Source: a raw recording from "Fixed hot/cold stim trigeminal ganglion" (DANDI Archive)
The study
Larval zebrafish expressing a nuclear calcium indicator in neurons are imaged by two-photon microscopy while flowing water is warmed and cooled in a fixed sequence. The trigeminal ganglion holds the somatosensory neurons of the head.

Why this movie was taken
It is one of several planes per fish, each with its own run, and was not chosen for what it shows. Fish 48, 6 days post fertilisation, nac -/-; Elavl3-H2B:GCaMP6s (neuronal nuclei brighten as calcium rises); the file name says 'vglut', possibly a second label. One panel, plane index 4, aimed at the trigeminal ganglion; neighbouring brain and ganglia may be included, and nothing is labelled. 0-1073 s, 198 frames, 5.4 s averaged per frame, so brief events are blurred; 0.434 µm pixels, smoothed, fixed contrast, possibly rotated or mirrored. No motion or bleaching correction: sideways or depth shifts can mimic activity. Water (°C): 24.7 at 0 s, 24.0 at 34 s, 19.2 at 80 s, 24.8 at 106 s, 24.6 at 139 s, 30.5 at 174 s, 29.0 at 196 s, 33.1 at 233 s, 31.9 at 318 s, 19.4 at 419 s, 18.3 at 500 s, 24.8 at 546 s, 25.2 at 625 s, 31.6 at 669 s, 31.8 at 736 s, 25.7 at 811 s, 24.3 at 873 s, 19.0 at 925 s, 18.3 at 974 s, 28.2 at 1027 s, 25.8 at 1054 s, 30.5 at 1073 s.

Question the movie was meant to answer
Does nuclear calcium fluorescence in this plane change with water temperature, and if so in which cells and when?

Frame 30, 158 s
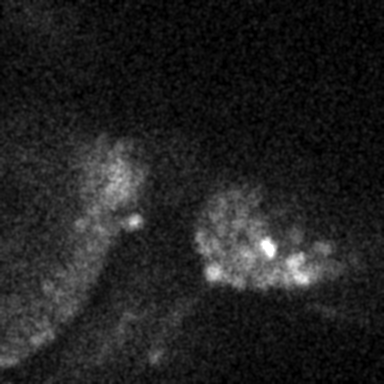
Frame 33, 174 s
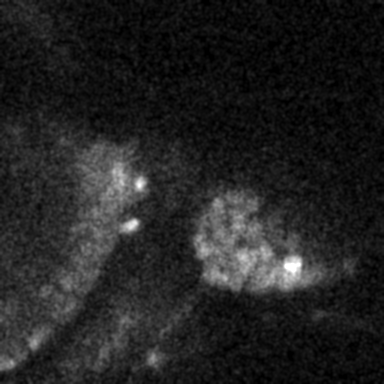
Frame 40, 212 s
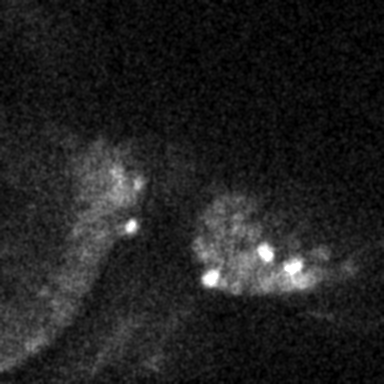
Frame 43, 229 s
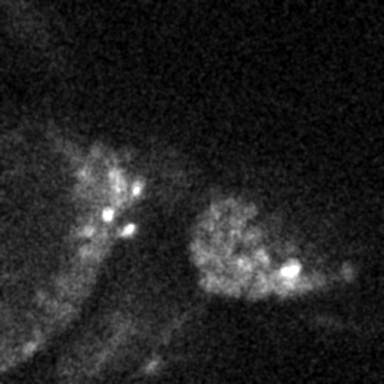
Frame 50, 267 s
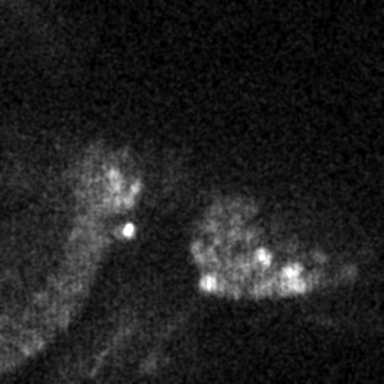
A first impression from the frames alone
Burst times partly coincide between separate runs, so the trigger may be locked to the protocol or rig. Seen here: bursts at 158, 212 and 267 s. The earlier summary, not these frames, reports bursts at 158, 212 and 267-272 s in a separate run of another plane of this fish, with others differing (234, 659 and 1013 s there; 223, 643, 664 and 1002 s here). Inference: spontaneous struggles should not recur at the same times across runs. Matching times suggest a stimulus-locked threshold. For 267 s, when heat was steady, a timed flow, valve or heater disturbance felt as touch is also possible.

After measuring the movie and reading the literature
Ganglion bursts mostly follow warm water
Small groups of cells in the presumed facial sensory ganglion flash together mostly when the water is warm (51 of 60 bursts in five runs from four fish); three bursts fall at identical times in two runs of one fish, two of them during shared warming and the third no more than chance can explain, so a hidden machine trigger is not shown.

What cannot be tested comes first: there are no valve, pump or heater logs, no tail record, and only two planes of this fish. A disturbance particular to its session therefore cannot be ruled out, and the cause of the bursts is unproven.

The observation is real. Four nuclei in the presumed trigeminal ganglion brighten together for about one 5.4 s frame while neighbouring patches stay flat. In another plane of the same fish, seven measured nuclei do likewise. Peaks at 158, 212 and 267 s share a frame in both runs: 3 of 12 bursts here, 3 of 9 there. The first list missed bursts at 414, 681, 708 and 741 s.

Most of the timing follows warm water. Across five runs from four fish, 51 of 60 onsets lie above 26 °C, where under half the time is spent. The association is significant in three of five runs taken singly, and in all shifted together (p=0.015). Warming below 25.5 °C gave no bursts in 84 frames, warming above it 21 in 96. The first ramp evoked a burst at 153-158 s in all five. So matches at 158 and 212 s need no hidden trigger. A sixth movie showed no clear burst group, and nine of 60 bursts came below 26 °C.

The 267 s match, in steady heat, is the informative one. Chance alone would give it 13% of the time. No burst occurs in that frame in three other fish, and hold timing across runs is at chance although a planted common burst is detected. Against this, same-frame matching of the two runs is p=0.04 overall and 0.005-0.007 for the strongest bursts, under a null that ignores ramps; onsets give 0.22-0.28 and one frame of tolerance about 0.5. Across all runs a slight excess remains after allowing for protocol phase (p=0.03).

Struggles are a possible trigger and would themselves follow heat, so the reader's premise that they cannot recur is weak. The evidence is mixed: tissue outside the ganglion moves more at bursts in four of five runs, but after matching for temperature only two of five keep this in steady heat, and none on ramps. The bursts are not all-or-none; the full group joined in 23 of 60.

Averaging 13 raw frames cannot create bright nuclei, but it coarsens timing, makes same-frame matches easier and hides whether movement or firing comes first. Drift was registered out. The nearest opened paper, PMC12633415, shows heat responses in zebrafish trigeminal neurons; what remains is a description of burst timing. The coincidence is probably ordinary.

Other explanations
1. Timed valve, pump or heater disturbance felt as touch at 267 s: 10%. For: same frame in 2 of 2 runs of fish 48; heat steady; strong-burst matching p=0.005-0.007. Against: 0 of 3 other fish burst at 267 s; hold alignment at chance. Needed test (rig logs, more planes of fish 48) could not be run.
2. Heat-evoked struggles reported by touch cells (compatible with the main explanation): 40%. For: displacement outside the ganglion is larger at bursts in 4 of 5 runs unmatched; in steady heat still so in 2 of 5 (fish 45 p=0.015, fish 60 p=0.002), with a third (fish 53) sideways only, p=0.017. Against: in steady heat no difference in either run of fish 48 (p=0.41, 0.17); on ramps no difference in any of the 4 testable runs (p=0.41-0.82); only 12 of 55 bursts exceed the non-burst 95th percentile.
3. Direct firing of heat-sensitive cells (also compatible): 35%. For: no bursts while warming below 25.5 °C; first-burst temperatures 26-31 °C. Against: same cells burst in cold; transient under steady heat; first burst comes at a lower temperature in the fourth ramp.
4. Motion, focus or averaging artefact making the brightening: 3%. A few fixed nuclei brighten while neighbours do not.

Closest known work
Nearest: PMC12633415 (opened passages). Same: calcium imaging of larval zebrafish trigeminal neurons that respond to heat. Differs: heat above 37 °C, paralysed fish, sparse trpa1b+ cells; the passages read give no repeated synchronous bursts. Left as new: burst timing at 26-34 °C in five runs, descriptive only.
PMC12151342 (opened passages). Same: temperature and its change guide larval swim starts. Differs: passages read do not cover trigeminal burst timing.
PMC5912907 (opened passages). Same: larvae move more as temperature rises; trigeminal calcium imaging. Differs: that imaging used chemicals.
PMC5499942 (opened passages). Same: mechanosensory neurons feed back during locomotion; trigeminal cells were among those silenced. Differs: no heat.
PMC6078762 tried, not in the collection.

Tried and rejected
Counting all nuclei: swamped by slow thermal and cold responses; replaced by co-active groups. Registration of fish 45 jumped up to 28 px at three frames; corrected before event detection. Motion from ganglion registration could be biased by bright burst cells; remeasured outside it and then temperature-matched, which removed the difference on ramps. 'All-or-none' volleys: rejected, 23 of 60 full. A 267 s trigger common to all fish: not supported. No clear group in rec_16127506 even with relaxed clustering; one looser group there is active at 174, 545, 632, 692 and 1008 s, two of these near 25 °C.

